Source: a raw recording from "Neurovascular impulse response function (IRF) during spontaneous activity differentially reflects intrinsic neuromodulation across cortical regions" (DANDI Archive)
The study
The authors image the dorsal cortex of awake, head-fixed mice during spontaneous activity and ask whether the coupling between neuronal activity and haemodynamics depends on neuromodulation. Pupil, whisking and body movement track arousal.

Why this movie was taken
It is one resting-state recording of many, not chosen for its content and possibly uneventful. Female Thy1-jRGECO1a mouse with a cannula, no stimulus; window over one hemisphere, anterior up (picture may be rotated or mirrored). Three panels show the same field: left, population neuronal calcium (jRGECO1a); middle, norepinephrine (GRAB-NE); right, total haemoglobin (blood volume, from reflectance; dilating vessels brighten). Each is change from the pixel's median over the clip: brighter is more, darker less. Black to white: calcium -3.8 to +7.4% dF/F, GRAB -3.0 to +3.9% dF/F, haemoglobin -2.8 to +2.1 uM. Clip 0-54 s, 181 frames 0.3 s apart; in the middle and right panels every second frame is interpolated. Smoothed; single cells not resolved; fluorescence haemoglobin-corrected, but vessel artefacts can remain; no motion or bleaching correction by the clip's makers. Spatial scale not recorded. Pupil, recorded separately, is 12-18% of eye diameter (median 15), largest around 44-46 s.

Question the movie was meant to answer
How do calcium, norepinephrine and blood volume vary over space and time at rest, and how do they relate to one another?

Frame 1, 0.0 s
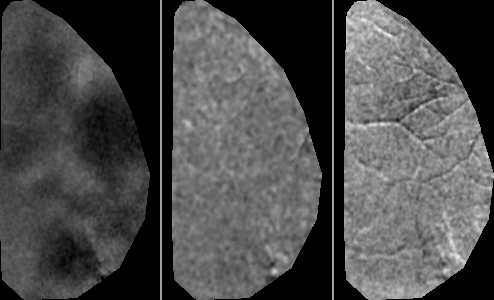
The dorsal cortex of an awake mouse is running on its own spontaneous activity, through three linked systems. Thy1-driven jRGECO1a reports pooled calcium in mainly excitatory pyramidal neurons, including their dendrites and axons in the upper layers. GRAB-NE reports extracellular norepinephrine, released by widely branching locus coeruleus axons that become more active with arousal. Total haemoglobin reports blood volume. In other work, active neurons and astrocytes dilate arterioles, so blood volume rises about a second or more after calcium, whereas norepinephrine can constrict vessels through adrenergic receptors. The recording asks whether that coupling shifts with neuromodulation.

At this moment the neurons are mostly at or below their median activity, and unevenly so. Calcium is lowest in a large lateral territory, probably somatosensory, and in a posterior one, probably visual, while a small anterolateral patch is relatively active. Neighbouring areas are therefore in different states. Norepinephrine sits near its median almost everywhere, with no sign of a release event. Blood volume is also near its median, slightly lower in anterolateral cortex. The large surface vessels have paired bright and dark edges, which suggests a slight brain shift rather than dilation. One frame cannot show whether the haemoglobin pattern follows earlier neuronal activity.

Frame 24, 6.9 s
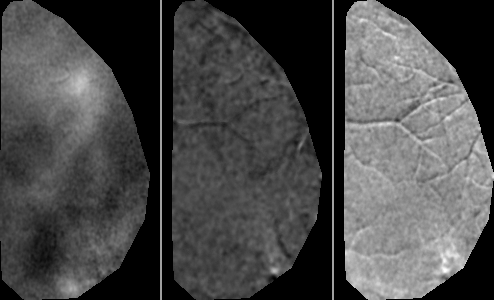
Neurons in different territories fire in brief, separate bursts, while norepinephrine falls and blood volume swings up and down across the whole hemisphere. Far-lateral, probably somatosensory, cortex bursts by 1.2 s, most of the hemisphere is briefly co-active at 3.3 s and low again by 3.6 s, and far-lateral cortex bursts more weakly at 4.5 s and strongly at 5.4 s. By 6.9 s calcium is highest in anterolateral cortex, while a posterior patch is low. The initial lateral trough was therefore a momentary phase. Pyramidal populations probably swing between synchronised active and silent periods, as known from quiet wakefulness, and the small pupil fits low arousal.

GRAB-NE drops to about -1.6% by 1.2 s, touches its median at 4.8 s and is down again from 5.4 to 6.6 s. A low average fits reduced locus coeruleus output, but jumps of more than 1% within 0.6 s are fast for clearance and carry vessel outlines, so incomplete haemoglobin correction or motion contributes. Blood volume rises by about 1 uM at 1.8 s, is back at its median by 3.0 s, rises again at 4.2 s and then settles just above it. Such whole-hemisphere swings are quick for arteriolar tone and follow no single burst; breathing, pulsation or movement may drive them.

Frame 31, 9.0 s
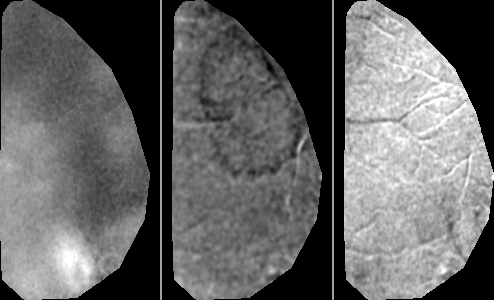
Pyramidal populations across the hemisphere fall nearly silent together, then reactivate territory by territory. Calcium drops first in the lateral, probably somatosensory, cortex at 7.2 s and is low almost everywhere by 7.5 s. A small lateral patch recovers at 7.8 s, medial cortex is active at 8.4 s, and after a brief lull a compact posterior patch, probably visual, fires strongly at 9.0 s, where calcium had been lowest. This resembles the down-to-up transitions of quiet wakefulness, with each area re-entering activity separately rather than in one clear travelling wave.

GRAB-NE recovers from about -1.6% at 6.6 s to near its median by 9.0 s. The sharp closed outline in anterior cortex is probably optical, since diffusing transmitter would not make such an edge; vessel contrast also reverses around 8.4 s, suggesting brain movement.

Blood volume rises modestly overall but much more in anterolateral cortex, which stands about 1 uM above the rest of the hemisphere at 8.4–9.0 s. That is the territory that fired at 6.9 s, so a response delayed by 1.5–2 s is plausible. The smaller hemisphere-wide rise occurs while norepinephrine recovers, which argues against relieved noradrenergic constriction as its cause.

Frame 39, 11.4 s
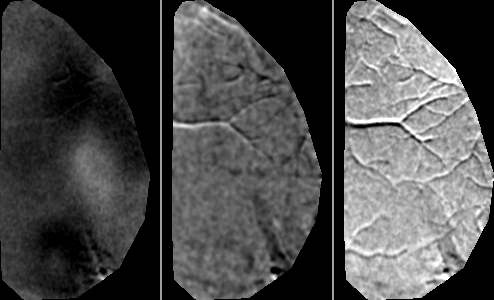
Activity passes from visual to somatosensory cortex, with the two territories in opposite states by the end. The posterior, probably visual, burst has largely faded by 9.3 s but recurs there at 10.2–10.5 s. Posterior calcium then collapses by 11.1–11.4 s, while a compact lateral, probably somatosensory, population becomes active and anterolateral cortex falls low. The jump between patches fits separately timed active and silent periods better than a continuous wave, though 0.3 s sampling could miss fast spread.

GRAB-NE jumps to about +0.5% at 10.2 s and is at -1.0% by 10.8 s, without following either calcium patch. The jump coincides with the onset of strong paired vessel edges, so brain displacement probably explains much of it. The closed anterior outline fades and returns with it, supporting an optical origin.

Hemisphere-wide blood volume dips at 10.2 s and partly recovers by 11.4 s. Posterior cortex does not share the dip: it stays high, about 0.6 uM above the rest at 10.2–10.8 s, roughly 1–2 s after the 9.0 s burst. This fits delayed local coupling. The paired edges mark a displacement that persists from 10.2 s, so readings next to vessels are less reliable than this broad tissue difference.

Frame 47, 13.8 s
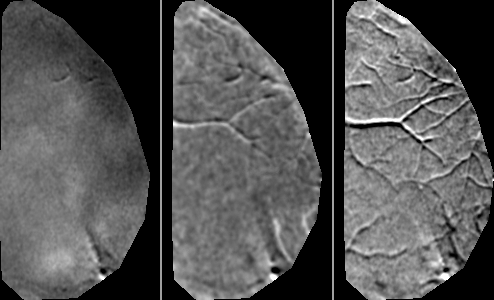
Pyramidal populations hand activity between medial–posterior, lateral and anterolateral cortex. The lateral, probably somatosensory, burst lasts until 11.7 s while anterolateral and posterior cortex stay silent. By 12.3 s medial and posterior neurons are active instead; a far-lateral group follows weakly at 12.6–12.9 s, a compact anterolateral group fires at 13.2 s, lateral activity returns around 13.5 s, and by 13.8 s the broad medial–posterior territory dominates again. The two clear posterior bursts, at 12.3 and 13.8 s, are 1.5 s apart, with only a weak rise between. Recurring up and down states are likely, but so few cycles do not show a regular rhythm.

Norepinephrine dips slightly until about 12.6 s, then recovers to near its median by 13.5–13.8 s. It does not follow the calcium swings.

Blood volume drops by 12.0 s, partly recovers at 12.6 s and is low again by 13.8 s, most of all anterolaterally. That could be a delayed response to the anterolateral silence of 11.1–11.7 s, although the 13.2 s burst there should soon oppose it, and the brain is still displaced. Noradrenergic constriction could contribute, but the fall begins before norepinephrine recovers, and reduced haemoglobin absorption, if undercorrected, could itself raise the GRAB-NE signal.

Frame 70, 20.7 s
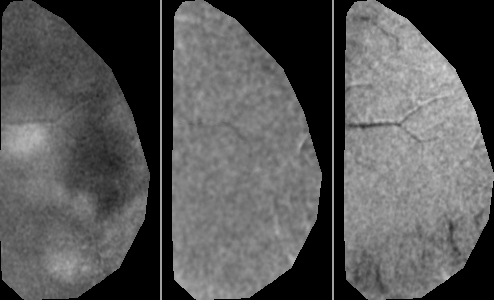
Pyramidal populations shift from broad co-activity into sharper, local bursts. Medial, posterior and posterolateral calcium is high together at 15.0 s, but medial and posterior neurons are near their median by 16.2 s while a lateral patch fires. A posterior, probably visual, burst at 17.4 s gives way to deep silence at 18.0–18.6 s, when lateral and anterior cortex burst strongly. At 20.1 s lateral, anterolateral and anterior territories fire again around a posterior zone at its lowest level; by 20.7 s a compact medial group and the posterior group are active beside a silent lateral, probably somatosensory, territory.

GRAB-NE and blood volume sometimes oppose each other: at 15.0 and 17.4 s GRAB-NE is raised and haemoglobin low. At 18.0 s both are raised, and at 19.2 s GRAB-NE is high with haemoglobin at its median. The opposition is therefore loose, and its second-scale reversals and matching vessel outlines suit residual haemoglobin absorption at least as well as noradrenergic constriction.

Around 20.7 s blood volume is higher anterolaterally and lower posteriorly. This matches the calcium pattern of 20.1 s, when the same anterolateral neurons fired and the posterior ones were silent, so local coupling with a delay under a second is plausible.

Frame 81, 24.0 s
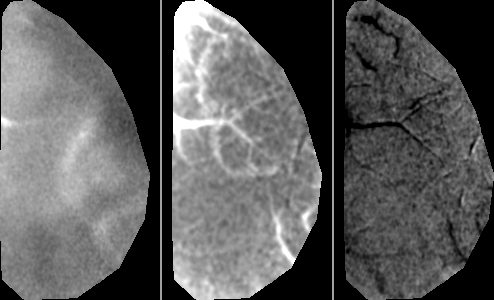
Pyramidal populations move from local bursts through a near-silent phase to broad co-activity, while blood volume rises and then falls sharply. The posterior, probably visual, neurons fall silent by 21.3 s, and most of the hemisphere is low at 22.2 s. Posterior cortex recovers at 22.8 s but drops again at 23.4 s, when far-lateral cortex bursts. At 23.7 s lateral, anterolateral and anterior neurons fire strongly together, and by 24.0 s medial, anterior and lateral neurons are all active, including a curved lateral band that is probably somatosensory.

Blood volume peaks at 22.8 s, then drops across the hemisphere within about 1.2 s. The large vessels change from bright to dark along their length, which fits loss of blood volume better than displacement alone.

GRAB-NE mirrors this, low at 22.2 s and high at 24.0 s. A norepinephrine surge constricting vessels is possible, but the GRAB-NE rise is strongest along vessels and anteromedially and small in lateral tissue. Reduced haemoglobin absorption probably explains much of it, leaving true release uncertain. The broad calcium rise is too recent to judge its vascular consequence.

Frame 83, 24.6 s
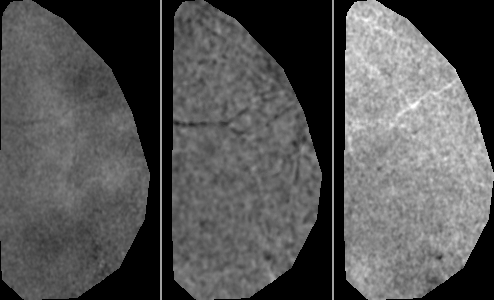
The hemisphere-wide blood-volume loss reverses within 0.6 s, too fast for arterioles to constrict and redilate. Total haemoglobin is low along the large vessels at 24.0 s and raised across most of the hemisphere at 24.6 s, while GRAB-NE falls from high to just below its median and loses its bright vessel outlines. The intermediate state at 24.3 s is interpolated, so it adds no timing. The earlier reading of 24.0 s as constriction is therefore doubtful: a pressure-driven emptying of veins, or a brief movement artefact, fits better, although the accelerometer average is only slightly raised around this time. A norepinephrine surge is also unlikely, since its apparent rise and fall mirror haemoglobin, and a mutant sensor that cannot respond to norepinephrine shows the same bright outlines over darkened veins in another mouse.

Pyramidal activity becomes local and then weakens. The curved lateral band, probably somatosensory, shrinks to a compact patch at its posterior end by 24.3 s, while anterolateral calcium falls below its median. By 24.6 s only modest calcium remains, centrally and far laterally, with posterior, probably visual, cortex near its median. This moving pattern ignores vessels and is probably neuronal, but the broad calcium level at 24.0 s may have been partly inflated, because a medial vessel was bright there too.

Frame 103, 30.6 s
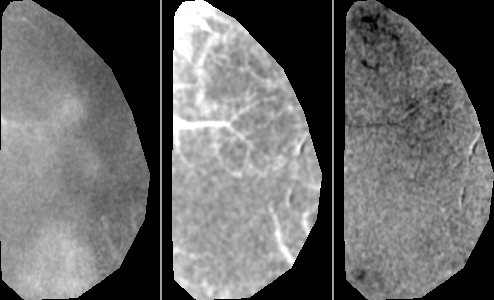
Pyramidal populations pass through strongly contrasting local states, then become broadly co-active. Anterior cortex is nearly silent at 25.5 s while posterior, probably visual, neurons are active; 0.3 s later far-lateral and anterolateral cortex burst hard, and by 26.1 s posterior cortex is deeply silent. At 26.7 s activity is reduced to a compact posterolateral patch. Anterolateral neurons are active at 27.6 s beside a silent posterior patch, posterior neurons fire at 28.2 s and medial ones at 29.1 s. A far-lateral group leads at 29.7 s, and by 30.6 s medial and posterior cortex are active together, though bright medial vessel contrast may inflate that breadth.

GRAB-NE stays within about 0.7% of its median until 28.8 s, is raised at 29.4 s and is high everywhere at 30.6 s. Its bright vessel tree and anteromedial peak, where haemoglobin is lowest, point to reduced absorption or movement, as at 24.0 s. Yet GRAB-NE also rises in posterior cortex, where blood volume is near its median, so some true norepinephrine release is possible; persistence would support it.

Hemisphere-wide blood volume dips at 25.8–26.4 s, is raised at 27.6 s and falls anteriorly by 30.6 s. The early dip is deepest anterolaterally, where neurons had just been silent, so a local contribution is possible within these broader swings.

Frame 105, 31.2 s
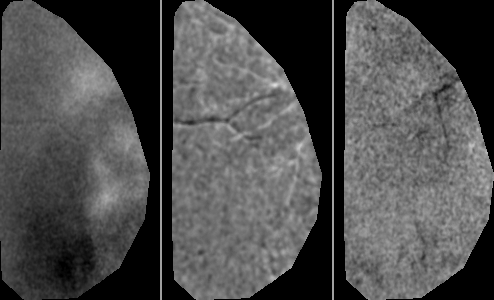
Pyramidal activity switches from medial–posterior to lateral cortex within 0.6 s. Posterior, probably visual, neurons fall from active at 30.6 s to well below median by 30.9 s, and remain deeply silent at 31.2 s. By then anterolateral, far-lateral and compact posterolateral groups are active, probably including somatosensory cortex. These separate lateral rises, against falling GRAB-NE, are probably neuronal: one territory enters a silent period as others become active. The posterior fall is fast but within the indicator's reach, since Thy1-jRGECO1a fluorescence halves in about 0.11–0.18 s after a response [PMC6181368]. A medial vessel loses its bright calcium outline too, so the breadth at 30.6 s may still have been partly inflated.

GRAB-NE returns to about its median by 31.2 s, and the main medial vessel turns from bright to dark. The apparent norepinephrine rise therefore did not persist, which weakens the case for release. Posterior haemoglobin changes little, so absorption alone does not explain the fall there; movement, or a brief release, remains possible.

Anterior blood volume partly recovers, while anterolateral vessels remain low. Any vascular response to the new lateral activity would come later.

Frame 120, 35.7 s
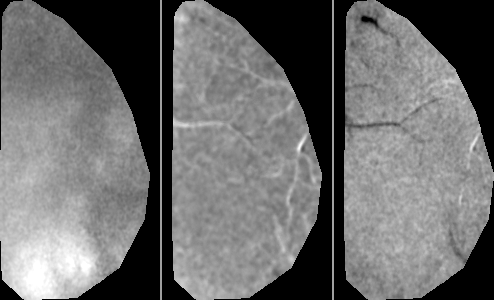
Posterior, probably visual, pyramidal neurons pass from silence into one of the strongest bursts so far. Only their medial part is active at 31.8 s, alongside lateral cortex, and the territory is deeply silent by 32.7–33.0 s. At 33.3 s lateral, probably somatosensory, neurons fire one of the clip's strongest local bursts beside that silence. Central neurons are active at 33.6 s, anterior and anterolateral groups at 34.2 s, then separate central and posterolateral patches at 34.8 s. By 35.7 s calcium is high across medial and posterior cortex, peaking posteriorly. The burst has no vessel outline, so it is probably neuronal: synchronised firing after a silent period.

GRAB-NE swings between about +1.3% at 32.4 s, when the closed anterior outline is bright, and -1.1% at 33.0 s. It is raised by about 1.1% throughout the tissue at 35.4 s, just before the posterior burst. Release accompanying this broad activation is possible, but no larger than the preceding swings, so it cannot be separated from them.

Blood volume rises by 33.6 s, falls abruptly at 34.2 s and recovers by 34.8 s. GRAB-NE vessels darken with it, unlike the earlier mirror-image swings, which favours movement over real blood loss. No posterior haemoglobin focus is evident at 35.7 s, but a response would come later.

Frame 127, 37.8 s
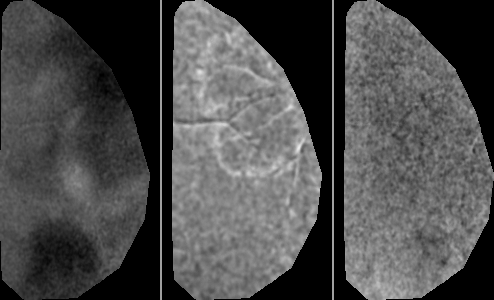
Posterior, probably visual, pyramidal neurons fire again and then fall silent as one territory. The 35.7 s burst shrinks to a posteromedial remnant by 36.3 s, while a curved lateral band, probably somatosensory, is active. By 37.2 s a compact central group is active, and at 37.5 s posterior and anterolateral neurons burst beside quiet lateral cortex. At 37.8 s a rounded posterior zone is far below median, and anterolateral cortex has also collapsed. That fall is at the fast limit of the indicator, whose fluorescence halves in 0.11–0.18 s in such mice [PMC6181368], so firing must have stopped almost at once. The neighbouring central group stays active, which favours a local silent period over whole-field movement.

Blood volume becomes relatively higher posteriorly around 36.6–37.2 s, about 1–1.5 s after the posterior burst, and lower anteriorly. This timing and place fit delayed neurovascular coupling, though the gradient is shallow.

GRAB-NE dips at 36.6 s and is raised by 37.2–37.8 s, at 37.2 s nearly evenly across the tissue. Sharp closed outlines return anteriorly and the medial vessel reverses contrast, so residual absorption or movement leaves norepinephrine release uncertain.

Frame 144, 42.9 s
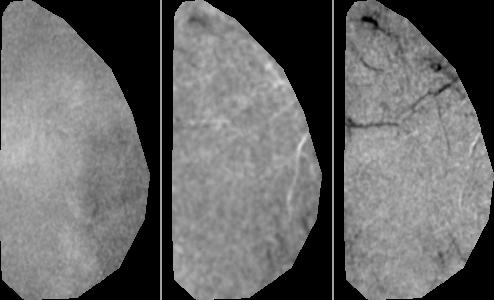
The cortex loses and regains blood volume in the largest swing so far, while pyramidal populations alternate local bursts with brief broad co-activity. Total haemoglobin falls to about -2 uM everywhere at 38.4 s and is back at its median by 39.0 s, too fast for arteriolar constriction. GRAB-NE rises then, but mainly in the closed anterior outline, so undercorrected absorption, displacement or venous emptying fits better than norepinephrine release.

Neuronal activity is low at 38.7 s apart from a small medial patch. Central and anterolateral neurons lead at 39.6 s, and far-lateral, probably somatosensory, cortex bursts at 40.2 s while posterior cortex is silent. Much of the hemisphere is active at 40.8 s and 42.0 s, but each time it fades; at 42.6 s posterior cortex is below its median again. By 42.9 s calcium is above median everywhere, most strongly medially. This smooth recruitment without calcium vessel outlines is probably neuronal. The accelerometer average for 42–44 s is the clip's highest, so movement may accompany it.

GRAB-NE is low at 40.2 s, and its rises at 40.8 and 42.0 s carry vessel outlines; it stands modestly above median at 42.6–42.9 s.

Blood volume is relatively raised laterally at 40.8–41.4 s, 0.6–1.2 s after the far-lateral burst, which supports local coupling. Dark anterior vessels at 42.9 s could be displacement or venous emptying.

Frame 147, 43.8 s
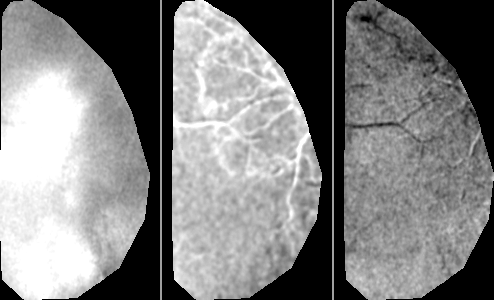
Medial and posterior pyramidal populations now fire in the strongest event so far, probably the cortical side of a small movement with arousal: the accelerometer average is highest in this period, at nearly three times its recording median, and the pupil is largest just afterward. Medial calcium builds through 43.5 s, then jumps by 43.8 s, together with posterior, probably visual, cortex. Both exceed the display range, so their peaks are hidden. Recruitment is graded rather than exclusive: even far-lateral cortex is about 2–3% above its median, and all of the imaged cortex takes part. In other Thy1-jRGECO1a mice, locomotion strongly engages hindpaw cortex and transiently activates visual cortex at onset [PMC10592480], which this medial and posterior pattern resembles.

GRAB-NE rises through the tissue to +1.5% at 43.2 s and +2.3% at 43.8 s, including posterior cortex without a vessel tree. Norepinephrine release is more credible here than before, although vessel outlines show contamination.

Blood volume is below its median at 43.2 s and begins to recover by 43.8 s. The loss is concentrated in the anterior and medial vessels, which darken without bright partner edges. These are probably draining veins, whose haemoglobin falls early in locomotion in other mice [PMC11931294]; noradrenergic constriction need not be invoked. Any dilation driven by this burst would come later.

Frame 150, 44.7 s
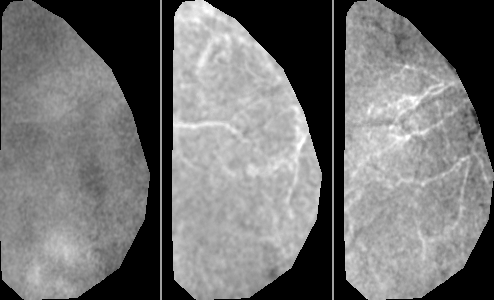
Pyramidal populations end their strong burst within 0.9 s, and the first convincing arterial dilation begins to show. Medial and posterior calcium is still near its peak at 44.1 s. At 44.4 s a compact group persists between the lateral, probably somatosensory, and posterior, probably visual, territories. By 44.7 s posterior activity is strongest but all cortex remains about 1–3% above its median, without the deep silence that followed earlier bursts, which fits an aroused state.

Thin surface vessels branching from the lateral edge brighten faintly by 44.4 s and clearly by 44.7 s, without dark partner edges, while the large medial vessel, probably a vein, stays slightly dark. This selectivity, and the delay of about a second from the steep calcium rise, suggest arterioles dilating in response to neuronal activity. Dilation extends into less active lateral cortex, perhaps by conduction along vessel walls or through arousal. The 44.7 s vascular state is interpolated, so the exact onset is uncertain.

GRAB-NE peaks at about +2.4% at 44.4 s, raised in tissue across the hemisphere while blood volume recovers to its median, so absorption alone does not account for it. This strengthens the case for real norepinephrine release. It is not proof: a mutant sensor that cannot respond to norepinephrine also rises by about 1–1.5% when another mouse's pupil dilates.

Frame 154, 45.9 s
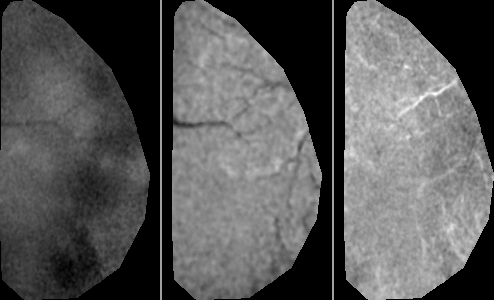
Pyramidal populations return to local bursts and silent gaps, so the arousal-like state inferred at 44.7 s was brief, even with the pupil near its largest. A compact lateral group, probably somatosensory, fires strongly at 45.0 s and has faded by 45.3 s. Posterior, probably visual, neurons are below median at 45.3 s, active at 45.6 s and deeply silent at 45.9 s, joined by lateral cortex. This rapid posterior switching may be an oscillation undersampled at 0.3 s.

The lateral arterial branches are brightest at 45.0 s, then mostly fade by 45.6 s, leaving one anterior branch clearly raised. Their rise preceded the lateral burst, which therefore cannot have caused it. Such rapid loss is unusual for relaxing arterioles, so the earlier dilation was probably exaggerated by movement, although the persistent branch may still be dilated.

GRAB-NE declines more slowly than calcium, from its peak to about +1.5% at 45.0 s and +1.3% at 45.6 s; the lower level at 45.9 s is interpolated. The elevation has thus lasted over five measured samples, about 2.4 s, longer than any earlier swing of this size. That persistence favours some real norepinephrine release, or at least a slow arousal-linked signal, while the medial vessel turning dark shows that optical contamination continues.

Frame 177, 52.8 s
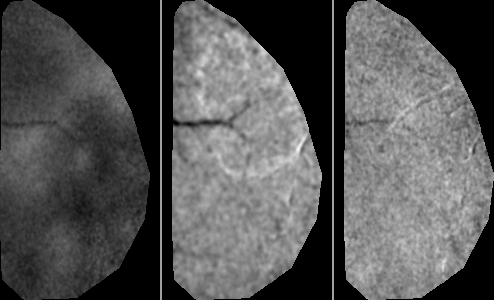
Pyramidal populations recruit much of anterior and lateral cortex in a second strong event, then fragment and quieten. At 47.1 s most cortex is low, deepest posteriorly and anteriorly; by 48.3 s far-lateral, probably somatosensory, and posterior, probably visual, groups fire. By 49.2 s activity is intense anteriorly and laterally around a sharply silent posterior zone. Far-lateral and posterior foci lead at 50.4 s, far-lateral cortex bursts strongly at 51.3 s, and a deep anterolateral silence follows at 52.2 s. By 52.8 s most cortex is low, with modest medial activity. GRAB-NE is near or below its median from 48.0 to 49.2 s, so broad recruitment needs no evident norepinephrine surge, unlike the possible release at 43.8 s.

Hemisphere-wide blood volume drops by about 1.5 uM at 47.4 s and recovers by 48.0 s, with GRAB-NE near its median and the anterior outline bright, so this is probably not constriction. After the 49.2 s burst, anterolateral cortex stands about 0.6–0.7 uM above the rest at 49.8–50.4 s. At 48.6 s blood volume was high everywhere without such a local excess, so the later rise fits delayed coupling over an ongoing global fluctuation.

GRAB-NE opposes haemoglobin at 48.0, 50.4 and 52.2 s but not at 47.4 s. Its rise at 52.2–52.8 s again carries the anterior outline and a reversed medial vessel, leaving release uncertain.

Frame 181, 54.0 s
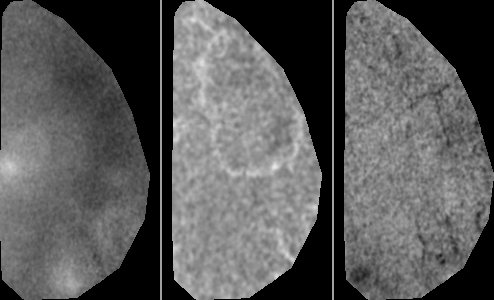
Pyramidal populations swing from near-silence to broad activity within 0.3 s, another fast down-to-up transition. A lateral strip, probably somatosensory, is silent at 53.1 s, and silence covers most medial and anterior cortex by 53.4 s, when far-lateral and compact posterior, probably visual, groups fire. At 53.7 s medial, anterior and central-lateral neurons become active while far-lateral cortex quietens; a bright medial vessel may inflate the breadth. By 54.0 s activity contracts mainly to a focus near the midline.

GRAB-NE falls uniformly by 53.4 s and rises above its median by 54.0 s. Haemoglobin changes too little to mirror the fall, but such rapid reversal, with the anterior outline returning, suits optical contamination better than norepinephrine clearance and release.

The lateral branches, probably arterial, darken by 54.0 s without paired edges. Constriction is possible, but one branch was bright at 52.8 s, so movement remains likely. The clip ends with neuronal switching clear, but norepinephrine's vascular role unresolved.

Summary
Pyramidal neurons, norepinephrine from locus coeruleus axons and cortical vessels form a linked system: in other work, neuronal activity dilates arterioles after about a second, while norepinephrine can constrict them. Here, pyramidal populations switched every few hundred milliseconds between bursts and silence, territory by territory. At 0 s lateral, probably somatosensory, and posterior, probably visual, cortex were low; by 13.8 s medial and posterior neurons were active; by 31.2 s lateral groups fired beside silent posterior cortex. At 42.9–44.4 s all cortex became active, most strongly medial and posterior, during the clip's largest average body movement and just before the largest pupil. A second strong event at 49.2 s engaged anterior and lateral cortex. GRAB-NE varied mostly hemisphere-wide, with one sustained rise at 43.2–45.6 s. Blood volume also swung across the whole hemisphere, most deeply at 38.4 s; smaller local differences followed calcium. At 54.0 s calcium was reduced mainly to a midline focus and a weaker posterior one.

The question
The movie answers partly. Calcium is the most local signal; about 80% of blood-volume variance and nearly 90% of GRAB-NE variance is shared across the hemisphere. With that shared part removed, blood volume follows local calcium by about 0.9 s: the correlation is 0.30, against a chance limit of 0.13, in both halves of the clip. Another recording of this mouse gives 0.34 at 1.2 s. Coupling is therefore present but modest, and visible in some bursts (posterior after 9.0 and 35.7 s, anterolateral after 49.2 s). The shared part of blood volume does not follow calcium; it often reverses within 0.6 s, which suits pulsation, breathing or movement better than arteriolar tone.

Slowly averaged, calcium, GRAB-NE and pupil rise together, low in the first 13 s and highest near 44 s. Strong calcium activity at 49.2 s nevertheless occurs with GRAB-NE at or just below its median. Slow GRAB-NE and blood volume run opposite, as constriction would predict, but undercorrected absorption would look the same, and a mutant sensor that cannot respond to norepinephrine also rises by about 1–1.5% as another mouse's pupil dilates. Whether norepinephrine changes the coupling remains unanswered here. In one recording of this mouse under noradrenergic blockade the local correlation peaks later, around 2 s, but barely clears chance.

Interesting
1. Posterior and lateral cortex often look opposite (11.4, 31.2 s), yet outside the 43.8 s event their calcium is essentially uncorrelated (0.04), whereas posterior and medial cortex rise together (0.67). The territories probably have separately timed up and down states rather than alternating, and no regular rhythm stands out. Independence is fairly certain, its cause is a guess. Faster imaging with local field potentials in both areas would test it.

2. At the 43.8 s event draining veins darken first and lateral, probably arterial, branches brighten at 44.4–45.0 s. In other mice, locomotion causes an early haemoglobin loss in large veins before cortex fills [PMC11931294], perhaps making room for it. A movement artefact is possible. Aligning many events to the accelerometer, with vessel diameters measured, would test this.

3. A closed anterior outline recurs in GRAB-NE (9.0, 38.4, 54.0 s), brightening when haemoglobin falls but absent from the haemoglobin map. The mutant sensor shows a similar curved border in another mouse, so norepinephrine is unlikely; overlying dural or regrowing tissue, or an edge of sensor expression, is possible. Confidence in an optical or tissue origin is moderate. Histology under the window would identify it.

